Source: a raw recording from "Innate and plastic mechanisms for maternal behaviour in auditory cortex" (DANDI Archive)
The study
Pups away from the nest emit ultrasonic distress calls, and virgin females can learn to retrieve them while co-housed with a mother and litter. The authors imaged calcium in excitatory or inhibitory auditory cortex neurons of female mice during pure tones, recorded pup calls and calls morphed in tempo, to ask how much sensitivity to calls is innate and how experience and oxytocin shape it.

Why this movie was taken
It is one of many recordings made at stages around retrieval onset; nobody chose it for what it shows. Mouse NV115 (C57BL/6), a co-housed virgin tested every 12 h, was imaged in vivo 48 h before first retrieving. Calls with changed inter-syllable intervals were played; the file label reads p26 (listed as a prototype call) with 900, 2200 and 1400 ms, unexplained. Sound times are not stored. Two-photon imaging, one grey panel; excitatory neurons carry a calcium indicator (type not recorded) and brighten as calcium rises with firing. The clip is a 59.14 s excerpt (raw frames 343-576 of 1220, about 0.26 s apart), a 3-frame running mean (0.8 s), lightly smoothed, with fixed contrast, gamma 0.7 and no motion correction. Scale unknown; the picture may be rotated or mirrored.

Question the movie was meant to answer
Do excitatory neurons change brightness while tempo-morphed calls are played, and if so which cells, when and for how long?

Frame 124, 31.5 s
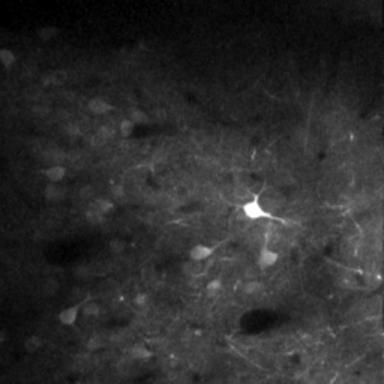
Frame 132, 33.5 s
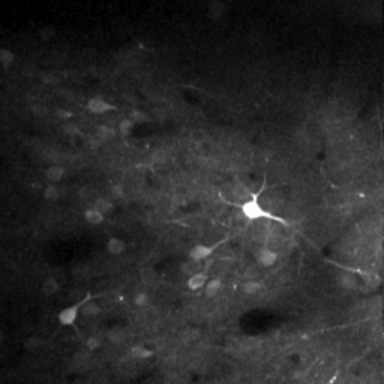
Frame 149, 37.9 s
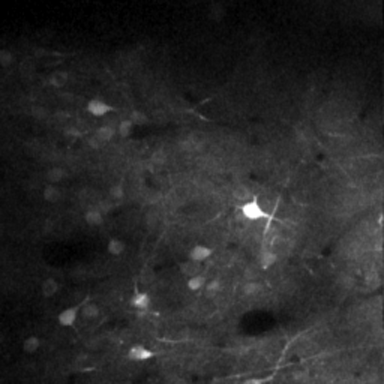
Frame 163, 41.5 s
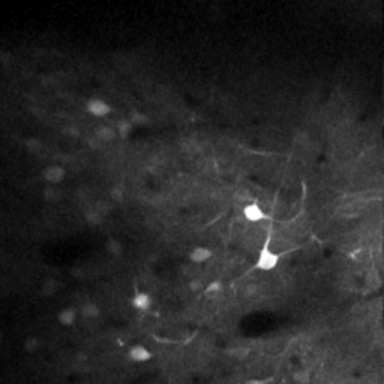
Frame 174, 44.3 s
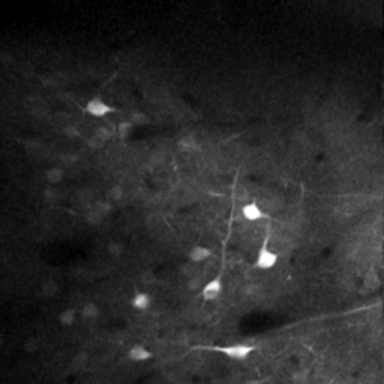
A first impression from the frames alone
The trunk of the first burst neuron may light up about three seconds before its soma. Seen in frames: a straight process is bright at 37.1-38.7 s, has mostly faded by 40.5 s, and the soma stays dim until about 40.4 s, when its strong burst begins. The process lies along nearly the same line as the trunk seen joined to the soma at 41.5 and 57-59 s. Established: back-propagating spikes normally make trunk and soma rise together, and dendrites can also generate local calcium events. Inference: this could be a dendritic event without somatic firing, perhaps strong distal input that preceded the burst. A neurite of another cell lying over the trunk is the main alternative. The notes treated this process only as a clue to trunk identity.

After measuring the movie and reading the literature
Line before the burst is probably another cell's
A thin process that brightens about four seconds before a neuron's burst looks like that neuron's trunk, but it crosses the real trunk at an angle, stays apart from it in all five bursts of the clip and lights again in a second recording with no burst following, so it most likely belongs to another cell.

The question was whether a cortical excitatory neuron's apical trunk showed a calcium event seconds before its cell body fired. Two things cannot be tested here: the parent cell of the early process is not in view, and no depth stack exists. Ownership is therefore inferred.

The event is real, once in this clip. From about frame 143 to 157 a straight process brightens by half (z about 11) while the soma stays dim. The soma's burst reaches half height 4.1 s later.

The geometry argues that this is not the trunk. In five of five bursts the lower trunk sits at the same place after registration, and in four of five the upper trunk does; the fifth reading is noisy. The process is 3 px to its right above the central neuron's dendrite and about 2 px to its left below, with about twice the tilt. It crosses as an X.

The activity argues the same way, less cleanly. Trunk-only pixels do not change in the early event (-4% and +1%) but rise in every burst. Process-only pixels are flat in the burst at frames 161-165, yet rise by 3-34% in the other four. In all five the upper change peaks on the trunk rather than on the process, so I read those rises as spill-over across 3 px. Trunk and soma reach half height within half a frame of each other in five of five bursts.

One sibling recording of the same field gives an independent test. The process lights again at frames 133-141 within half a pixel of its position here. The soma is flat and no burst follows in 25 frames. A weaker second event there is not counted. Trunk pixels also rise there twice with the soma flat, but the signal is off the trunk or spread sideways. The four-second lead is best read as chance timing (inference from one clear sibling event).

Processing did not make the event. The three-frame mean blurs timing by about one frame, not sixteen, and local movement was under 1 px. There is no depth projection, but one optical plane has thickness, and overlap within it is what makes the process look like the trunk. Clipping flattens the soma's largest bursts. The excerpt holds 234 of 1220 raw frames, so how often the process and bursts coincide overall is unknown.

I commit at about 94% to a neurite of another labelled cell. A second dendrite of the same neuron keeps about 4%. PMC6974354, opened at a check, already warns of such overlap and reports tight trunk-soma coupling; nothing beyond another example is left. The record does not discuss trunk events, and the paper could not be opened.

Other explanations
1. Local calcium event in the burst neuron's own trunk, about 1%. For: nearly the same line by eye; trunk pixels do rise without the soma in the sibling movie (+35% at frames 88-94 and at 220-229, soma +2% and +1%). Against: offset, tilt and unchanged trunk-only pixels here; those sibling rises peak 3-4 px off the trunk or form a broad sideways band, as other crossing processes would.
2. Event in a second dendrite of the same neuron, about 4%. For: the lower end fades near the soma's left flank; small rises on its pixels in 4 of 5 bursts. Against: no rise in the frame 161-165 burst, the upper change peaks on the trunk in 5 of 5, and it lights in the sibling with the soma flat. That spikes should invade a branch so near the soma is established knowledge, not tested in this cell.
3. Movement or focus change shifting the trunk, below 1%. Against: local shift in the event is under 1 px in y and 0.3 px in x, and no comparable paired loss at the trunk position in rows 193-206 or 228-233.
4. Display scaling, saturation or noise, below 1%. Against: z about 11 over ten frames. The central cell is clipped (about 31,740 counts) but lies off the measured segments.
5. Dendrite of the clipped central neuron, about 1%. Clipping hides its changes, so this is only weakly tested.

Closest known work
PMC6974354 (passages read): soma, trunk and tuft calcium in layer 5 neurons of awake mouse visual cortex. Same: trunk and soma highly coupled and few distal-only events, as in the five bursts here; it warns that axons or dendrites of other labelled cells can give apparent local signals even in sparse labelling, and excludes overlaps. Differs: reconstructed, sparsely labelled cells in another area. Nothing is left as new beyond one more example.
PMC6821494 (not opened; abstract only): most dendritic transients coincide with global events, motor cortex.
PMC8815790 (not opened; abstract only): false transients from neighbouring sources in neuron traces, a general method.

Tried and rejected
Whole-trunk slope fits were partly confounded by the central cell's dendrite near rows 205-220, so separated bands were used. A seed map did not trace the process to a soma. The upper process pixels also rise at frames 109-112, just before another burst; the difference image shows a differently tilted process there, with the lower segment at +1%, so I do not count it as a repeat. At frames 91-98 lower trunk pixels rise 51% with the soma (+50%) under a broad sideways process; its source was not separated. A bright dot at (265,267) also rises before the burst, half-rise frame 150 against 145, so one continuous neurite is unproved.

